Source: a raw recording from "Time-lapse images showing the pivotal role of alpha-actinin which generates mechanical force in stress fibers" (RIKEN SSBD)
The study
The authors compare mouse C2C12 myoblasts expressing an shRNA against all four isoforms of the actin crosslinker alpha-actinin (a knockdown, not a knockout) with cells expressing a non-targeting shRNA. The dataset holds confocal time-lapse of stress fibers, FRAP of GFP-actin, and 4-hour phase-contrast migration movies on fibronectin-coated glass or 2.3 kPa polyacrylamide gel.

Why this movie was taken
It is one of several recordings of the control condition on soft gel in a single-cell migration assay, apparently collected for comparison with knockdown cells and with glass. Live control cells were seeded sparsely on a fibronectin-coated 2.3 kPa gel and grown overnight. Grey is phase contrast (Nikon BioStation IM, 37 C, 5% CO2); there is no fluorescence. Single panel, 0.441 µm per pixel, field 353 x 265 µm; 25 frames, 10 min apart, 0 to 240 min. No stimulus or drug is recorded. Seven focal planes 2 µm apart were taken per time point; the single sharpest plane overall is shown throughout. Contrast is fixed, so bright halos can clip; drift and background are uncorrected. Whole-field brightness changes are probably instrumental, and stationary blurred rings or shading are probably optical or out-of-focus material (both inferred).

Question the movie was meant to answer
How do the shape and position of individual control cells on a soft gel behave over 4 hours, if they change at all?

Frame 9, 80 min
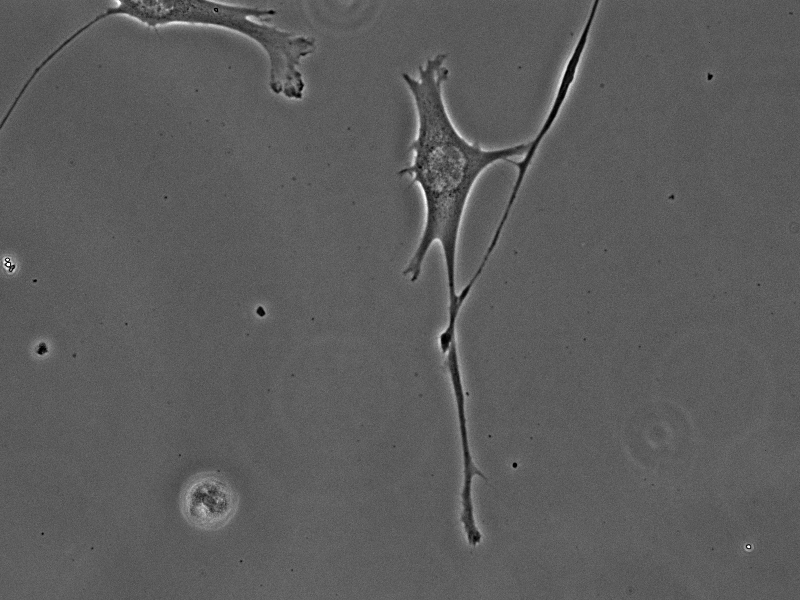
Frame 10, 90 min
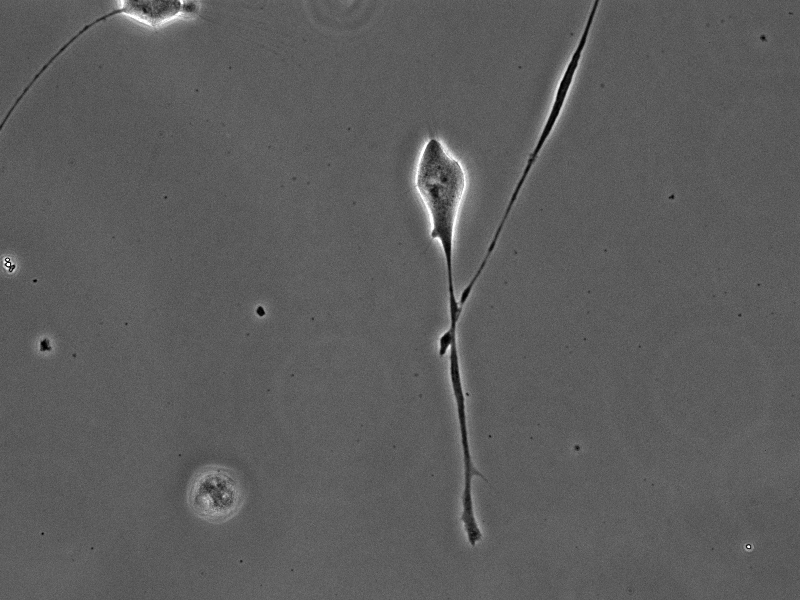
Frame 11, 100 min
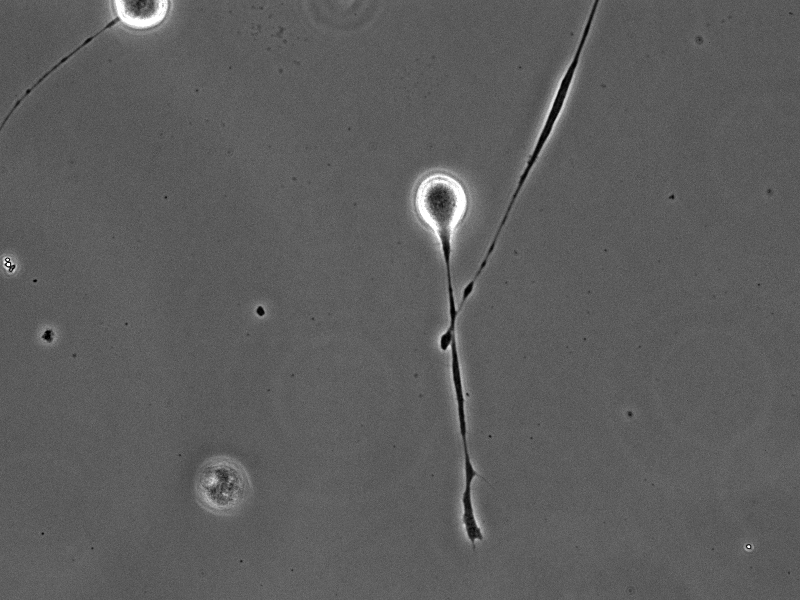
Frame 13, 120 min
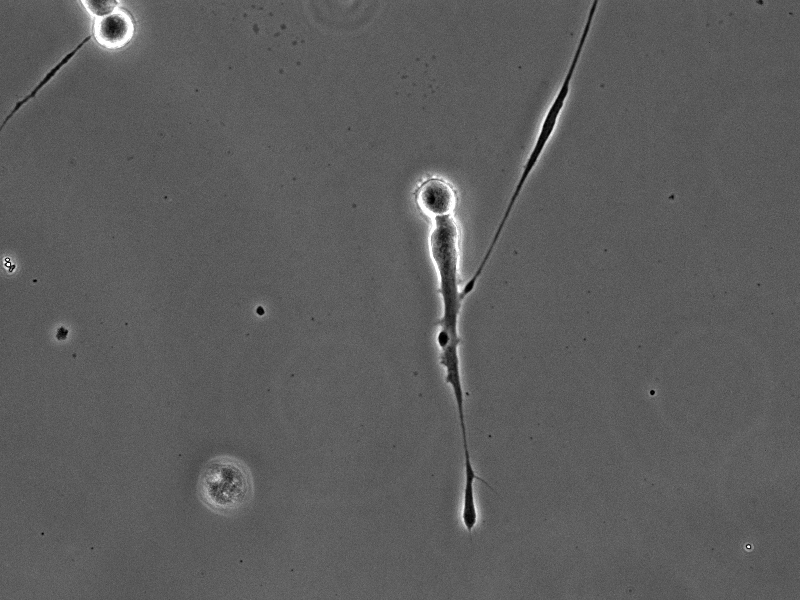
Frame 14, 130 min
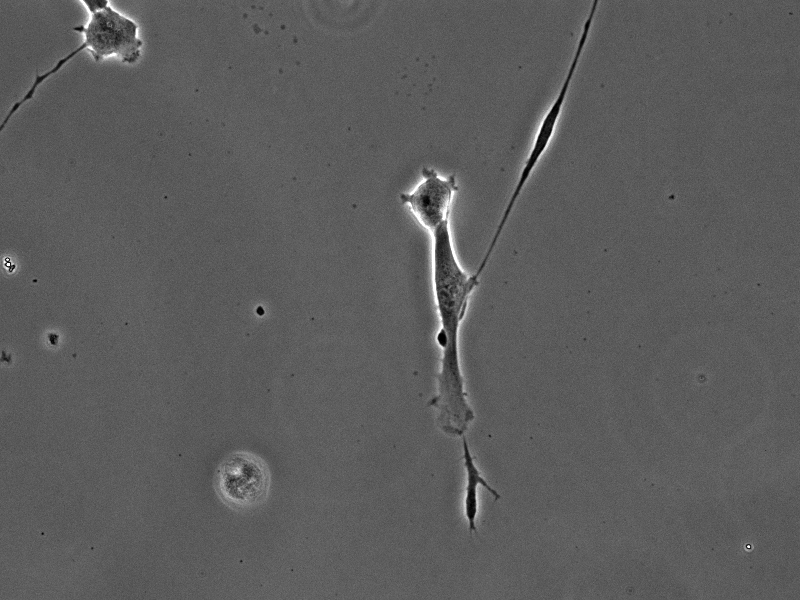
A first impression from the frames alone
The daughters reoccupy the mother's last interphase footprint, including her lateral contact on the neighbour's process. Seen: at 80 min the mother has a forward arm, a side arm attached to the neighbour's process, and a long tail. All but the tail are withdrawn by 90-100 min. By 190-200 min the upper sister's forward edge is back near the mother's forward tip. Her side fibre regrows as an arm that meets the process at 210-220 min, by eye within about 5-10 µm of where the mother's arm held it. The tail daughter runs down the old tail. The arm the mother lost between 40 and 60 min, before mitosis, is not rebuilt. Known: retraction fibres and retained adhesions can guide respreading. Inference: the mother leaves an adhesive map covering her last sites, and it lasts about 100 min, longer than simple respreading. The notes treat only the tail as inherited. The process is also simply the nearest object, so a chance encounter remains possible.

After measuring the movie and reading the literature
Daughter cells only partly refill their mother's outline
After one muscle precursor cell divided on soft gel, a daughter spread back over the mother's last front and touched the same neighbour at about the same place, but of five fully withdrawn arms in three divisions only these two were restored, so there is no general rebuilding of the mother's outline.

The tests that would show memory came out against a general rule or cannot be run. Of five arms fully withdrawn at mitosis in three divisions, two were restored, both by one daughter in the main movie. Persistence of adhesions or fibres needs labels or ablation and is untested.

A control myoblast with a forward arm, a side arm touching a neighbour's process, a lower-left arm and a long tail rounds up at 80-100 min. Fields are stable to 0.2 px after frame 1. The movie shows one of seven focal planes at 10 min intervals: this cannot create the outline match, but it can hide thin fibres and brief contacts.

The return to the front is real. The mother's forward tips are 48 µm from any cell at 120 min and under 5 µm from 180 min. The upper sister's spread area is 74-81% inside the mother's 80 min outline at 180-200 min, 59-66% later, and 39% or less inside her 20 and 40 min outlines by 200 min. Against uniqueness, a 10 degree rotation fits slightly better until 210 min, and at most half the mother's area, tail excluded, is re-covered. The mother had also moved, so a nearer outline fits better anyway. The other daughter reuses the tail.

The side contact returns to within about 4 µm at 200 and 220 min (mother s=62-64, daughter 60 and 61-64; ambiguous at 210). First contact is also where the process is nearest the daughter's body (foot 65 and 60 µm). Later the foot moves to 53-55 while contact stays at 64-67, which proximity alone does not explain but ordinary adhesion does.

The whole-outline claim fails. The main mother's lower-left arm is not rebuilt. In 0204_5, which shows the second mother in full, the left fork with a surviving stump is refilled, but the lower daughter's right-hand part lies only 0-19% inside the mother's outline at 160-220 min, no better than rotated outlines; it nears the upper right tip at 240 min (8.9 µm). In the knockdown division the upward branch is not rebuilt, although a stump persisted at first. Five of six surviving processes or stumps were reused.

Specks appear at the main mother's withdrawn tips, and retraction fibres are visible in 0204_5. Their role is inference: most specks at the 0204_5 right arm were not recovered, and speck enrichment is not sharp in angle. A ring row near the main side arm is optical.

The best reading is known respreading along what stays attached. Ganguli et al. (PMC7614879) state and quantify footprint reoccupation in control cells. What is left is one confounded neighbour contact. The source paper was not found; its record does not mention division.

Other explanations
A. Adhesive map of the whole last outline lasting about 100 min (first reader), about 10%. For: 70-80 min outlines beat 20-40 min ones in the main movie; forward tip and side contact match. Against: three of five withdrawn arms not restored; the 0204_5 lower daughter's right part avoids the outline until 240 min; no fibre or unambiguous deposit resolved along the main side arm at 100-130 min. Thin fibres or 10 min gaps could hide some. A weaker version limited to some sites remains open.
B. Nearest-object encounter for the side arm, about 65% for that element. For: first contact s=60-61 µm versus body foot 65 and 60 µm at 200 and 210 min. Against: at 220-240 min contact is 64-67 while the foot is 53-55, i.e. the arm stays put as the body moves (adhesion could do this); the side spike at 160-190 min already points the mother's way.
C. Division axis or shift of the mother: the upper sister moves away from its tail-ward sister, so the forward match is expected, and the latest outline beats older ones because the mother moved (her own 80 min area was only 36-57% inside her 10-30 min outlines). Not separable here.
D. Artefact: drift excluded. A row of ring specks near y=147 px recurs at the same camera coordinates in 0204_5 and is optical.

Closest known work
PMC7614879 (Ganguli 2023, passages read) is nearest: it states that daughters respread along retraction fibres to re-occupy the mother's interphase footprint, citing earlier work, and its control MCF10A cells take up the mother's shape by Jaccard index; Ras cells with severed fibres do not. Same: footprint reoccupation. Differs: epithelial cells, overlap scaled and aligned, no neighbour contact. Left as new: at most one restored neighbour contact, confounded.
PMC8257581 (d'Alessandro 2021, passages read): migrating MDCK cells leave long-lived fibronectin/laminin footprints that steer later movement; no mitosis.
PMC6122981 (returned passages read): adhesion loss in G2; no footprint test in them.
PMC10104879 (abstract only): mitotic cells reduce matrix adhesion and strengthen adhesion to neighbours; here the side contact is lost at 90 min.
PMC10431708 (abstract only): fibroblast tracks as spatial memory for cancer cells.

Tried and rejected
Strict speck enrichment: main 5 specks, 14.1 per 10,000 px versus rotated median 4.8 and max 12.0 beyond 30 degrees, but equal counts at +/-10-20 degrees; 0204_5 23.8 versus 5.3 (max 19.0), with larger raw counts at other angles. An earlier version included debris at top left in the main movie; not used there. Camera-fixed specks overall are only modestly above chance (93 shared versus 40-78 at shifts); only the ring row is called optical.
Side-prong distances of a check picked up the neighbour's process; the a check contact scan mixed in another cell; the upper ends of the mother's contact spans in a check include her tail. Replaced by the a check profiles.
Non-dividing controls: NT 0207_9 gave 1.00 everywhere, a failed mask, rejected. NT 0204_8 left cell gave 0.21-0.43 at 100-110 min lag, five comparisons of a migrating cell: too few to serve as a null.
Automatic KD distances dropped because of phase rings and a neighbour; KD is by eye. Rotation nulls are biased by the tail axis and are not a test of mechanism.

